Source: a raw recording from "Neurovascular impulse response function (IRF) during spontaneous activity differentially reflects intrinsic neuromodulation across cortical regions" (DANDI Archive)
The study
The authors image the dorsal cortex of awake, head-fixed mice through cranial windows during spontaneous activity, and ask whether the coupling between neuronal activity and haemodynamics depends on neuromodulation. Pupil, whisking and body movement track arousal.

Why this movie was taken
It is one resting-state recording of many, not chosen for its content; no stimulus or drug. Female Thy1-jRGECO1a mouse with a cannula; window over one hemisphere, anterior up (picture may be rotated or mirrored). Left: population neuronal calcium (jRGECO1a). Middle: norepinephrine (GRAB-NE). Right: total haemoglobin (blood volume; dilating vessels brighten). Same field in each; grey shows change from each pixel's clip median, brighter is more. Ranges: calcium -6.1 to +8.0%, GRAB ±3.0%, haemoglobin ±2.3 µM. A 54 s excerpt of a 10 Hz recording, 181 frames 0.3 s apart; middle and right are sampled every 0.6 s, with alternate frames interpolated. Smoothed; single cells not resolved; fluorescence corrected for haemoglobin, but vessel artefacts can remain; motion and bleaching not corrected by the movie makers. Pupil (recording median 36% of eye diameter) is 28-29% at 20-24 s and 40-43% at 36-50 s. No spatial scale.

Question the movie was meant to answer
How do spontaneous calcium, norepinephrine and blood volume vary across the cortex and over time, and how do they relate to one another and to arousal?

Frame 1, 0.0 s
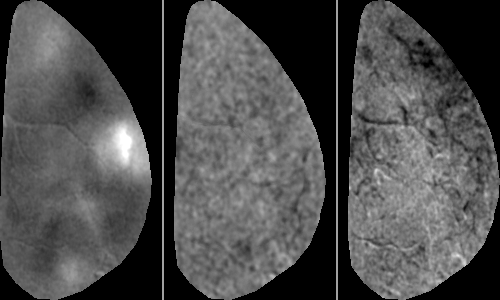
The dorsal cortex of this awake mouse is a sheet of excitatory, mostly pyramidal neurons carrying jRGECO1a under Thy1, fed by pial and penetrating vessels and supplied with norepinephrine by locus coeruleus axons. In other work, local firing raises calcium within fractions of a second and arterioles dilate about a second later, while norepinephrine rises with arousal across wide areas and can constrict vessels, so the same firing need not always draw the same blood. The recording probes that relationship without a stimulus.

At this moment the cortex is active in patches. One lateral population, probably in somatosensory cortex, fires strongly enough to saturate the calcium range, while a weaker frontal patch and faint posterior ones are raised and the territory just anterior to the strong focus sits below its median. GRAB-NE is close to its median nearly everywhere, so this burst comes without an obvious norepinephrine surge. Haemoglobin is low along the anterolateral cortex and slightly higher in medial and posterior parenchyma, with no matching increase at the calcium focus. The vessels there may not yet have responded, or coupling may be weak; one frame cannot separate these. The norepinephrine map shows almost no vessel outlines, so brain displacement matters little at this moment.

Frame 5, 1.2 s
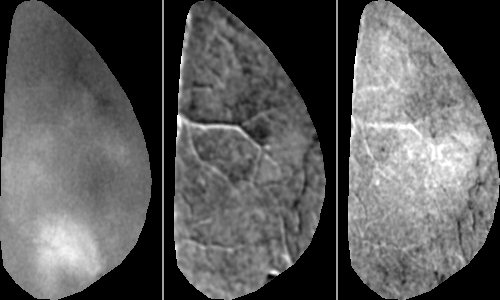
The lateral, probably somatosensory, population fires in repeated bursts rather than one: its calcium falls by 0.3 s, rebuilds, saturates over a larger area at 0.9 s, then drops to near its median within one sample. As it falls silent, a posterior population, probably visual, becomes strongly active after sitting below its median. No wave is visible crossing between them at this sampling, so a handover through cortico-cortical or thalamic input is only a guess.

Haemoglobin now rises over the lateral focus and adjacent parenchyma, building through the interval and persisting after calcium has dropped. This favours delayed vascular recruitment over the weak coupling I left open, although the frontal and medial rise suggests a broader component too. The newly active posterior area has no matching rise yet.

GRAB-NE shows no clear widespread increase, with slightly lower signal anteriorly; its paired bright and dark vessel edges probably reflect brain movement, which may also exaggerate the haemoglobin change along the large vessel.

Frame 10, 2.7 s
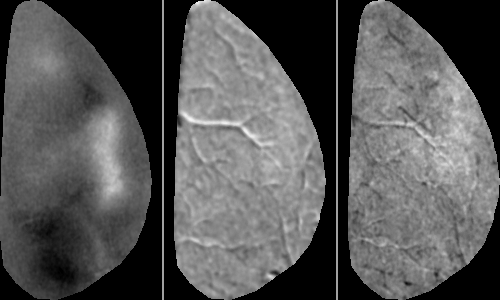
Activity now sweeps through the cortex rather than only switching between patches. The posterior, probably visual, population fades by 1.8 s and is well below its median from 2.1 s, probably a pause in firing after its burst. A somatosensory patch then appears at 2.1 s, becomes an arc reaching into frontal cortex at 2.4 s, and at 2.7 s is a strong, narrow lateral band where calcium had been low. This outward shift suggests a travelling wave, perhaps carried by cortico-cortical connections, although sequential thalamic drive could look similar.

The posterior burst draws a brief local response: about 0.6 s after it, at 1.8 s, posterior blood volume has risen by about 0.5 µM, more than twice the rise across the whole hemisphere. It stays lower than elsewhere because it started lower. Haemoglobin then falls broadly by 2.4 s, with the lateral parenchyma staying highest, probably as the earlier dilation relaxes.

GRAB-NE rises modestly and almost uniformly. Norepinephrine-driven constriction could link this to the falling blood volume, but incomplete haemoglobin correction would give the same opposition.

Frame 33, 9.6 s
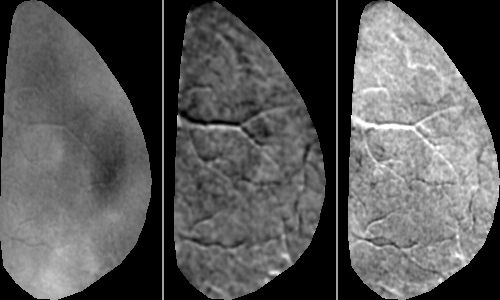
Somatosensory and posterior, probably visual, populations now burst strongly in turn, on top of swings they share. The lateral band has gone silent by 3.9 s as posterior cortex becomes active; the pattern reverses at 5.1 s, and by 6.0 s lateral and frontal calcium falls deeply while a posterior patch fires. At 7.8 s an arc from frontolateral to lateral cortex saturates over silent posterior cortex, and at 9.3 s posterior cortex saturates while the lateral territory is low. The turn-taking is not strict: both are raised at 3.0 s and both are low at 5.4 s. Rhythmic thalamocortical drive or competition between networks could produce this.

Haemoglobin is high anterolaterally at 3.9 s, about a second after the lateral band. After the 7.8 s arc, lateral blood volume holds at 8.4-9.0 s while medial and posterior cortex falls, a second hint of delayed local recruitment. By 9.6 s it has risen across the hemisphere, strongest frontally where calcium is low, so local firing alone does not explain it.

GRAB-NE is low during both haemoglobin rises, fitting relief of noradrenergic constriction, but both signals are lowish at 7.2 s, so they are not simple mirrors. GRAB-NE also drops by 1.3% within 0.6 s at 8.4-9.0 s, abruptly enough that part of the signal may be optical.

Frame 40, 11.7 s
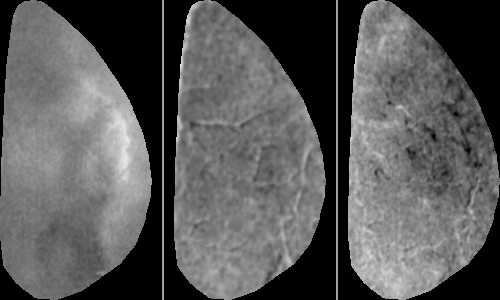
Posterior, probably visual, cortex now shows the clearest local neurovascular coupling so far. It keeps firing after its saturated burst of 9.3 s, fires again at 9.9 s together with medial and posterolateral populations, and outlasts them at 10.2 s. Blood volume rises across the whole hemisphere to its highest so far at 10.2 s, most strongly medially. By 10.8 s calcium is low across most of the cortex, probably a shared pause in firing, and the frontal and anterolateral blood volume has fallen back, but posterior haemoglobin reaches its peak, about 0.9 s after the second burst. A broad dilation and a local posterior one therefore overlap.

GRAB-NE recovers broadly from its trough by 10.8 s, then eases slightly. Noradrenergic constriction could contribute to the anterolateral fall. Posterior GRAB-NE rises highest exactly where blood volume is highest, and it brightens along the same posterolateral vessels. This is not the inverse artefact expected from uncorrected absorption, but overcorrection would produce it, so the posterior rise need not be norepinephrine.

Posterior and medial neurons rebound at 11.1 s; at 11.7 s the lateral band fires again as posterior calcium falls. Blood volume there remains low, as expected if dilation lags.

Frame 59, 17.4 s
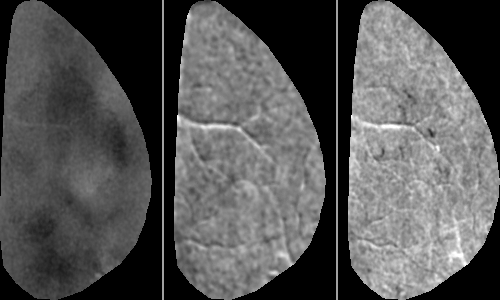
Cortical populations keep taking turns, but blood volume tracks them inconsistently. After the lateral band, somatosensory cortex falls deeply silent by 12.6 s while a posterior, probably visual, patch and a small frontolateral focus fire. Activity occupies medial and posterolateral cortex by 13.5 s; after a shared pause at 14.4 s posterior neurons burst at 14.7 s, and a somatosensory arc with a posteromedial patch follows at 15.6 s. A strong posterior burst at 16.5 s gives way to low calcium by 17.4 s, probably another shared pause in firing.

Haemoglobin is high anterolaterally at 13.5 s, 0.9 to 1.8 s after nearby frontolateral and lateral firing, supporting delayed local dilation. The 14.7 s posterior burst is followed by almost no posterior change. After the 16.5 s burst posterior blood volume climbs by about 0.6 µM to 17.4 s, but the rest of the cortex climbs too, so a local response is at most marginal against the widespread one.

GRAB-NE dips broadly by 16.8 s as blood volume recovers, fitting relief of constriction, yet blood volume stays raised when GRAB-NE rebounds at 17.4 s. Delayed vascular responses could explain this. Paired vessel edges at 12.6 s suggest brain movement, making those amplitudes less secure.

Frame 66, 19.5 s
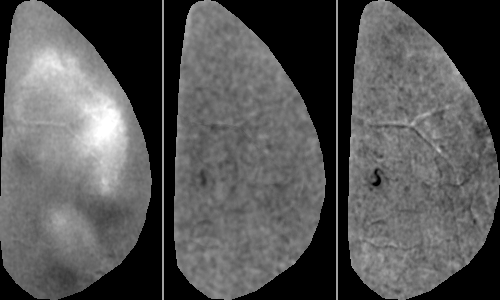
Posterior, probably visual, populations burst, pause and burst again while the rest of the cortex is mostly quiet, then somatosensory and frontal neurons recruit together. Posterior calcium peaks at 18.0 s alongside a brief lateral focus, drops deeply by 18.3 s, and is high again at 18.6 s, weakening until 19.2 s. Lateral and frontal populations are then deeply low, yet by 19.5 s they form a saturated arc. A rebound after silence, driven by thalamic or cortico-cortical input, is plausible.

GRAB-NE rises broadly to 18.0-18.6 s, then falls below its median. Blood volume drops across the hemisphere as it rises, fitting constriction or residual absorption, with brain movement adding to the vessel contrast at 18.0 s. But haemoglobin stays low as GRAB-NE falls, so the two are not simple mirrors. The paired posterior bursts draw almost no posterior blood: it is only slightly raised by 19.2 s. The lateral focus draws no clear increase either.

One small curved medial vessel loses signal progressively from 18.6 s, perhaps focal constriction, though residual movement is possible. The new arc's vascular response is not yet due.

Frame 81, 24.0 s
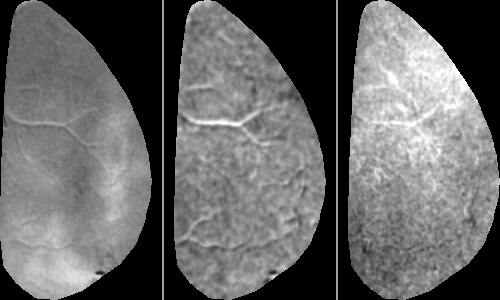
With the pupil small at this stage, a low-arousal sign, the cortical vessels swing widely from constriction to dilation. The arc gives way by 20.4 s to a lateral pause, when lateral blood volume has recovered to about its median and is slightly raised anterolaterally, a modest response at the expected delay. At 21.0 s haemoglobin falls by about 1 µM across the hemisphere and along the full width of the large vessel, suggesting pial constriction. GRAB-NE is still below its median then and rises only afterwards, to 21.6 s, so a norepinephrine surge cannot have started this fall, though it may prolong it. GRAB-NE has dropped by 23.4 s as anterior haemoglobin climbs, which would fit relief of constriction; vessel edges at 22.5 s suggest movement.

Local firing probably shapes the rebound: a frontolateral focus at 22.5 s precedes it, while deeply quiet posterior cortex stays low in blood. However, dilation spreads beyond that focus, and the equally active posterolateral one draws less. Posterior neurons fire at 24.0 s, too recently to judge.

The small medial vessel's dark segment shifts shape before brightening, so passing changes in red-cell content now rival focal constriction.

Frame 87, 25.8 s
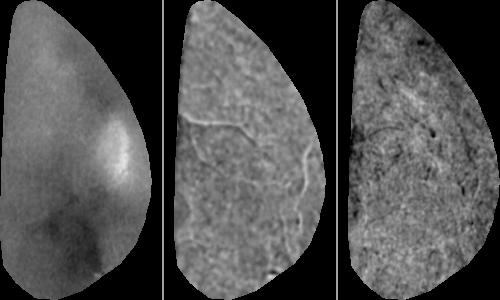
With the pupil having just been small, posterior, probably visual, neurons cycle quickly between firing and silence. Their calcium is high at 24.0-24.3 s, deeply low at 24.9 s, high again at 25.2 s and low at 25.8 s, the two lows about 0.9 s apart. Lateral populations fire during both lows: a posterolateral band at 24.9 s, then a saturated, probably somatosensory focus at 25.8 s. This resembles slow up-and-down states, though the animal is not clearly at rest, since body movement stays above the recording's median, and 0.3 s sampling may hide faster steps.

The anterior dilation collapses mostly by 24.6 s, while posterior blood volume rises from its low to above its median, fitting a delayed response to the 24.0 s posterior burst. Lateral haemoglobin is low at 25.8 s despite the band 0.9 s before, so coupling there looks weak or masked.

GRAB-NE is flat while the anterior blood volume falls, so a norepinephrine surge does not explain that fall. It then rises briefly at 25.2 s, by about 1% posteriorly and hardly at all frontally, together with the posterior burst. Vessel edges sharpen in both maps until 25.2 s, suggesting movement and making these amplitudes less secure.

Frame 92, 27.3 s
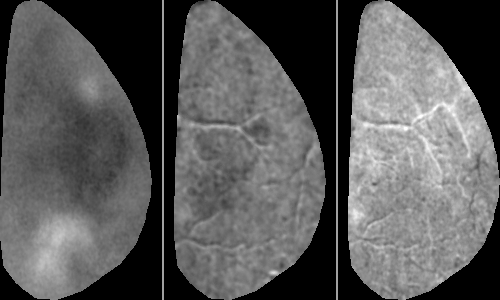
Pial arteries feeding the anterior cortex probably dilate here. After staying low to 26.4 s, haemoglobin climbs by 27.0 s across frontal and anterolateral parenchyma and along a branching vessel. That branch shines when GRAB-NE shows almost no vessel edges, so movement is a weaker explanation than before, although edges return at 27.3 s, a partly interpolated sample.

Lateral, probably somatosensory, neurons cycle in about 1.2 s: firing at 25.8 s, deeply silent at 26.1 s, refilling as an arc at 26.7 s, saturated at 27.0 s and silent again at 27.3 s. Frontal and anterolateral neurons fire at 26.4 s, then posterior ones from 26.7 s, suggesting a rebound spreading through cortico-cortical or thalamic drive.

The dilation follows the 25.8 s focus at the expected delay, so the low blood volume there may have been early rather than weakly coupled. Yet it extends well anterior of that focus. GRAB-NE falls broadly as it develops, most clearly centrally, fitting relief of constriction or residual absorption.

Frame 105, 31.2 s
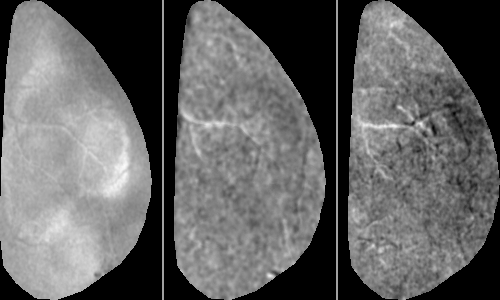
GRAB-NE and blood volume oppose each other here, then briefly rise together. GRAB-NE climbs broadly from its central trough by 28.2 s and stays raised to 30.0 s, as haemoglobin falls between 27.6 and 28.2 s and is lowest medially at 29.4 s, fitting noradrenergic constriction. At 30.0 s, however, anterior blood volume is high while GRAB-NE is still raised there, so neither constriction nor inverse absorption explains both phases. A frontolateral burst that saturates at 29.1 s precedes this dilation by about 0.9 s and probably drove it, though it covers more cortex than that focus.

Posterior, probably visual, neurons saturate at 28.5 s and are deeply low by 29.1 s; blood volume there is slightly raised at 28.8-29.4 s, a delayed local response that has gone by 30.0 s.

Lateral neurons are deeply silent along a curved rim at 30.6 s, with a focus firing beside it. By 30.9 s nearly all frontal, medial and lateral cortex is silent, sparing posterior cortex, one of the deepest calcium troughs so far. At 31.2 s the rim saturates amid a hemisphere-wide calcium rise, probably a rebound. GRAB-NE and haemoglobin hardly move through this swing. Anterolateral haemoglobin is low, but this burst's response is not yet due. Vessel traces remain in calcium, so the hemisphere-wide amplitude is less secure.

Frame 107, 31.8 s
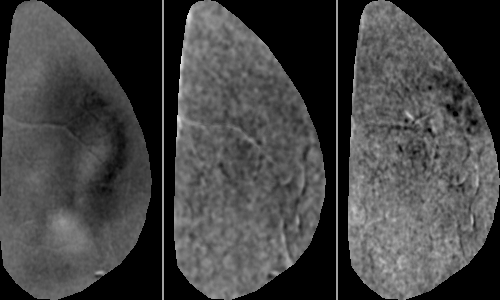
Lateral, probably somatosensory, neurons fall from a saturated burst to deep silence within one swing of their fast up-and-down activity. The curved rim was low at 30.6-30.9 s, saturated at 31.2 s, below its median at 31.5 s and deeply low by 31.8 s, about the same interval as the swing near 27 s. The silence then spreads into frontolateral and posterolateral cortex, probably as a shared down state, while a posterior, probably visual, focus keeps firing and a strip just inside the rim is less suppressed. Neither other signal shows this rim, so the local pause is probably neuronal even if the hemisphere-wide swing was partly artefact.

Blood volume eases anteriorly and stays lowest anterolaterally, with posterior parenchyma near its median. There is no lateral response yet to the 31.2 s burst, but 0.6 s is early to judge. GRAB-NE falls broadly by about 0.8%, without any preceding surge that would explain the silence. The large vessel's haemoglobin reversal and the paired lateral vessel edges suggest movement rather than constriction.

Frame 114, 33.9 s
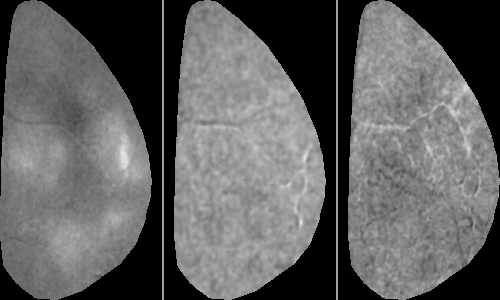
GRAB-NE rises broadly here, yet pial vessels supplying anterolateral cortex appear to dilate. Parenchymal GRAB-NE climbs to about 0.8% by 33.6 s and stays raised at 33.9 s, possibly a brief norepinephrine release. The large vessel's GRAB-NE contrast weakens between 32.4 and 33.0 s, so the earlier frontal and vessel surge is probably artefact.

Lateral, probably somatosensory, neurons stay silent to 32.4 s as posterior cortex also falls deeply low and an anterolateral focus fires. An arc then recruits at 33.0 s, its rim is silent at 33.3 s, and a focus saturates at 33.9 s alongside medial and posterior activity, continuing the fast swings.

Haemoglobin stays low laterally at 32.4 s, so the 31.2 s burst drew no prompt rise. By 33.6-33.9 s the branching vessels fill and anterior parenchyma recovers, at a plausible delay after the anterolateral focus and arc. Local firing may be outweighing noradrenergic constriction there, while medial blood volume stays lower.

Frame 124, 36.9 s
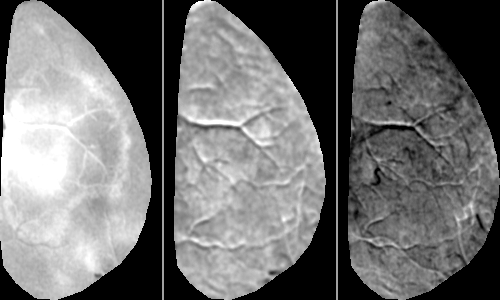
The cortex switches to a more active, aroused state here, and the neurons lead. From 34.2 s calcium stays above its median over nearly the whole hemisphere, first with a strong lateral and posterolateral burst to 35.4 s, then with medial and posterior populations; at 36.0 s only posterior cortex dips. The pupil is already above the recording median over 34-36 s. By 36.9 s medial populations, probably limb and trunk sensorimotor cortex, saturate as the pupil enters its large phase. Body movement over 34-37 s is recorded as lower than just before, so a bout of movement is not the obvious cause.

GRAB-NE is near its median from 34.8 to 36.0 s and broadly high only from 36.6 s, about two seconds after the calcium rise began. Norepinephrine therefore cannot have started the activation, though an earlier brief GRAB-NE rise at 33.6 s could have. Vessel edges also sharpen in all three maps from 36.6 s, fitting brain displacement, so amplitudes near vessels are insecure, but the medial activation is not vessel-shaped.

Blood volume peaks widely at 34.8 s, soon after the medial and lateral firing, then falls centrally from 35.4 s and frontally last. That fall begins while GRAB-NE is low, so the new rise cannot have started it. Vascular recoil could contribute. The medial burst's haemodynamic response is not yet due.

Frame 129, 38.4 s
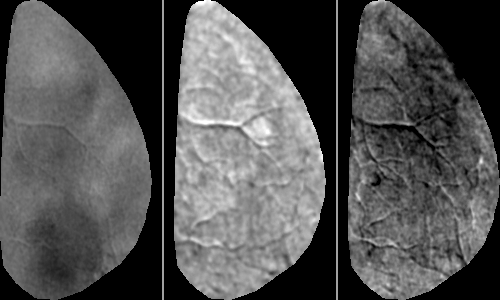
GRAB-NE stays high across the cortex while the arousal-linked burst hands over and then collapses, and the vessels answer it only weakly. Medial sensorimotor neurons drop from saturation within 0.3 s as posterior, probably visual, neurons saturate at 37.2 s. Posterior firing then falls into a focal pause by 37.8 s while a lateral rim and later a posterolateral patch remain active. By 38.4 s calcium is low across the hemisphere, deepest posteriorly, so firing can still pause deeply with raised GRAB-NE and a large pupil.

Haemoglobin recovers to near median over medial, posterior and lateral parenchyma at 37.8 s, about 0.9 s after the medial burst, but falls again centrally and anterolaterally by 38.4 s. Noradrenergic constriction could curtail the dilation. The evidence is only suggestive, because the rise of about 1.3% is within the size a norepinephrine-insensitive mutant sensor shows when the pupil dilates in another mouse of this dataset, and elsewhere a widefield norepinephrine sensor responded much as plain GFP did (PMC12119086). GRAB-NE is brightest between the large vessel's branches, where blood volume is low; residual absorption could contribute there, and persistent vessel edges still suggest brain displacement.

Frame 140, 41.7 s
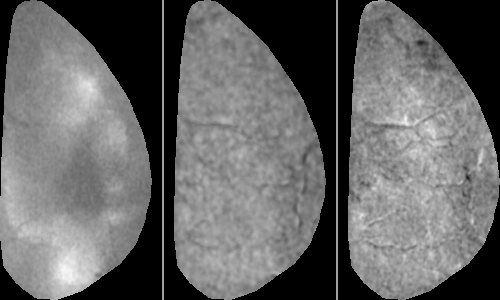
The GRAB-NE surge ends here, and blood volume sinks to its lowest so far before it recovers. GRAB-NE stays broadly high to 39.6 s, drops towards its median by 40.2 s and is low at 40.8-41.4 s, although the pupil is still recorded as large. If it reports norepinephrine, release is transient within a longer aroused state, perhaps because the pupil relaxes slowly or is sustained by other inputs, such as cholinergic ones.

Haemoglobin is low at 39.0 s, recovers partly, then falls hemisphere-wide to a deeper minimum at 40.8 s, after GRAB-NE has already fallen. A lagging noradrenergic constriction could do this, but simple relief could not, and the widespread calcium pause at 39.6-40.8 s could contribute by withdrawing local drive. Blood volume then climbs by 41.4-41.7 s, most clearly around the branching vessel, after central firing at 40.2-40.5 s.

Posterior, probably visual, neurons saturate at 39.0 s and are deeply silent by 39.6 s, yet no distinct posterior blood-volume peak follows by 40.5 s, perhaps curtailed by lingering noradrenergic tone. Vessel contrast in GRAB-NE is strongest at 39.6 s, suggesting movement.

The fast calcium swings persist: a lateral strip falls silent at 40.2 s, a focus fires there by 40.5 s, and posterior cortex follows at 41.1 s. By 41.7 s frontolateral, lateral, medial and posterior populations are active around a quieter, probably somatosensory, centre.

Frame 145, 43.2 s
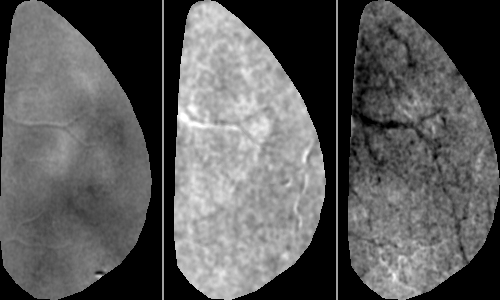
A second GRAB-NE surge starts with the pupil still large, at first together with blood volume. Between 41.4 and 42.0 s both signals rise sharply over most of the hemisphere, so neither constriction nor inverse absorption describes that step. GRAB-NE then stays high to 43.2 s while haemoglobin falls from 42.6 s, frontally and medially. The large branching vessel darkens too, and darkens further by 43.2 s as its GRAB-NE edge weakens, so constriction looks more likely than displacement alone. The fall trails the GRAB-NE rise by about 0.6 s, as a noradrenergic constriction might, though recoil from the preceding dilation would look similar. Body movement and whisking are recorded as low at this time, so movement is unlikely to drive the surge.

Posterior, probably visual, neurons burst at 41.1 s and saturate widely at 42.0 s, as the surge begins, then fall deeply silent by 42.9 s along with medial cortex. Posterior blood volume is high at 42.0 s, and small posterior vessels fill by 42.6 s and stay raised at 43.2 s, a local response that survives high GRAB-NE. My earlier idea that noradrenergic tone suppressed the posterior response near 39 s is therefore incomplete; burst size or timing probably matters too.

Somatosensory and posterolateral neurons fire along a curved border during the posterior silence at 42.9 s, then quiet by 43.2 s as a weaker focus appears more medially.

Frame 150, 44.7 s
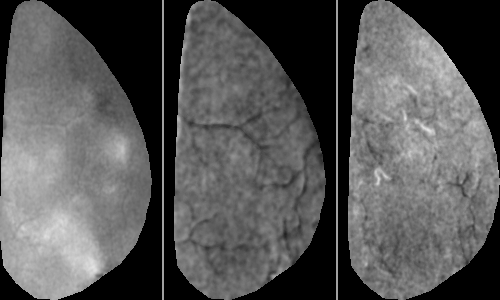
The second GRAB-NE surge ends and blood volume rebounds, but mainly where neurons have not just been silent. GRAB-NE is already falling by 43.8 s, is below its median by 44.4 s and lower still at 44.7 s. Frontal, anterolateral and central haemoglobin rises by 44.7 s, a partly interpolated sample, fitting relief of noradrenergic constriction. The large vessel stays low in blood to 44.4 s while its GRAB-NE edge sharpens and then fades, strengthening the case for real constriction, although brain displacement probably peaks at 43.8 s.

Posterior, probably visual, neurons are deeply suppressed at 43.5-44.4 s, easing briefly at 44.1 s, then fire strongly at 44.7 s. This pause outlasts the earlier 0.9 s swings, so their timing is not fixed. Posterior blood volume loses its earlier rise and stays lowish, probably because of the pause; the new burst's response is not yet due. Lateral, probably somatosensory, neurons rebound at 44.1-44.4 s, and, with the earlier central focus, may add to the dilation.

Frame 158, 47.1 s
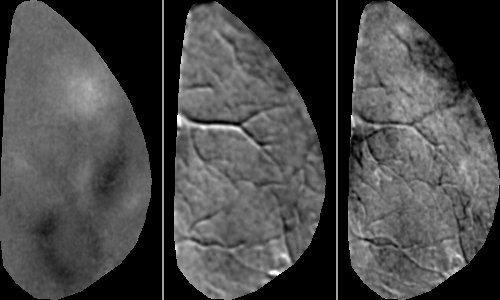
Pial vessels and parenchyma of the anterior cortex probably dilate and then constrict as GRAB-NE rebounds. GRAB-NE bottoms at 45.0 s, when haemoglobin peaks anteriorly and along the large vessel and its branches. GRAB-NE is above its median by 45.6 s, while blood volume is still high, and haemoglobin falls hemisphere-wide by 46.2 s, deepest anterolaterally. That lag would fit noradrenergic constriction and is not an instantaneous absorption error. It does not prove constriction, since a mutant sensor blind to norepinephrine also leads falls in blood volume by 1-2 s in another mouse of this dataset. Strong paired vessel edges from 46.8 s indicate brain movement, so later vessel amplitudes are insecure.

Posterior, probably visual, neurons stop firing after their 44.7 s burst and are deeply silent in a rounded territory by 45.6 s. Their blood volume has recovered by then, probably the delayed response to the burst, before the wider fall overtakes it.

Lateral, probably somatosensory, neurons build an arc during that silence and saturate at 46.2 s; by 46.5 s they are low and a broad frontal patch fires instead, shrinking to a frontolateral focus by 47.1 s. A lateral patch stays relatively high in haemoglobin near the earlier arc, suggesting local dilation that partly offsets constriction.

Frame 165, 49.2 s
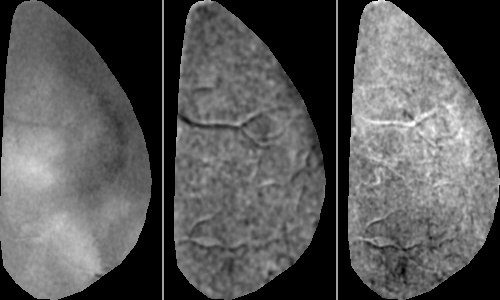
Anterior and lateral vessels swing from low to high blood volume here as GRAB-NE briefly rises and falls, leaving posterior cortex behind. GRAB-NE peaks modestly at 48.6 s everywhere except posteriorly, when haemoglobin is low hemisphere-wide and the large vessel is dark. By 49.2 s GRAB-NE is below its median, and blood fills the large vessel and anterior and lateral parenchyma. The vessel brightens along its width without paired edges, so dilation explains it better than movement. Yet both signals flip within one 0.6 s sample, the vessel darkens in GRAB-NE as it brightens in haemoglobin, and vessel traces appear in calcium at 48.6 s, so residual absorption probably contributes to the opposition.

Local firing probably shapes where blood returns. Lateral, probably somatosensory, neurons are deeply silent at 47.4 s, form a focus at 48.0 s and a saturated arc at 48.6 s, about a second or less before the rise. Posterior, probably visual, neurons stay mostly silent until 48.6 s, and blood volume there remains low at 49.2 s. Posterior and medial neurons now fire as the lateral rim quiets; their vascular response is not yet due.

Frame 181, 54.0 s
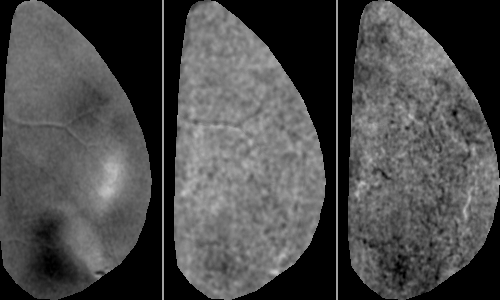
The cortex produces two of its strongest widespread bursts here as the animal moves most and the pupil returns to its usual size. After posterior, probably visual, neurons saturate at 49.5 s, medial and posterior populations saturate amid a hemisphere-wide calcium rise at 50.4 s, and again more weakly at 51.3 s. GRAB-NE stays near its median through both, so such bursts do not need a GRAB-NE surge.

Posterior cortex gets its delayed blood-volume rise: fuller posterior vessels and parenchyma at 50.1-50.7 s follow the 49.2-49.5 s firing, so the low blood volume there was early rather than uncoupled. Blood volume dips anteriorly at 51.0 s, then is high across the hemisphere at 51.6-52.2 s, 0.3-1.2 s or more after the widespread bursts.

Posterior neurons are suppressed by 51.9 s, fire briefly at 52.2 s, fall deeply silent at 52.8 s, burst at 53.1 s and are silent again to 54.0 s beside a still-active posterolateral strip. Posterior haemoglobin declines from 52.2 s, and at 54.0 s blood volume is low hemisphere-wide, deepest posteriorly, so the 53.1 s burst draws no visible rise. GRAB-NE is at its median then and slightly low posteriorly, so noradrenergic constriction does not explain the fall; withdrawal of posterior firing may.

A lateral, probably somatosensory, focus fires at 53.1 s and sits more posteriorly by 54.0 s. Strong vessel edges at 52.2-53.4 s indicate movement, making the intervening vascular change insecure.

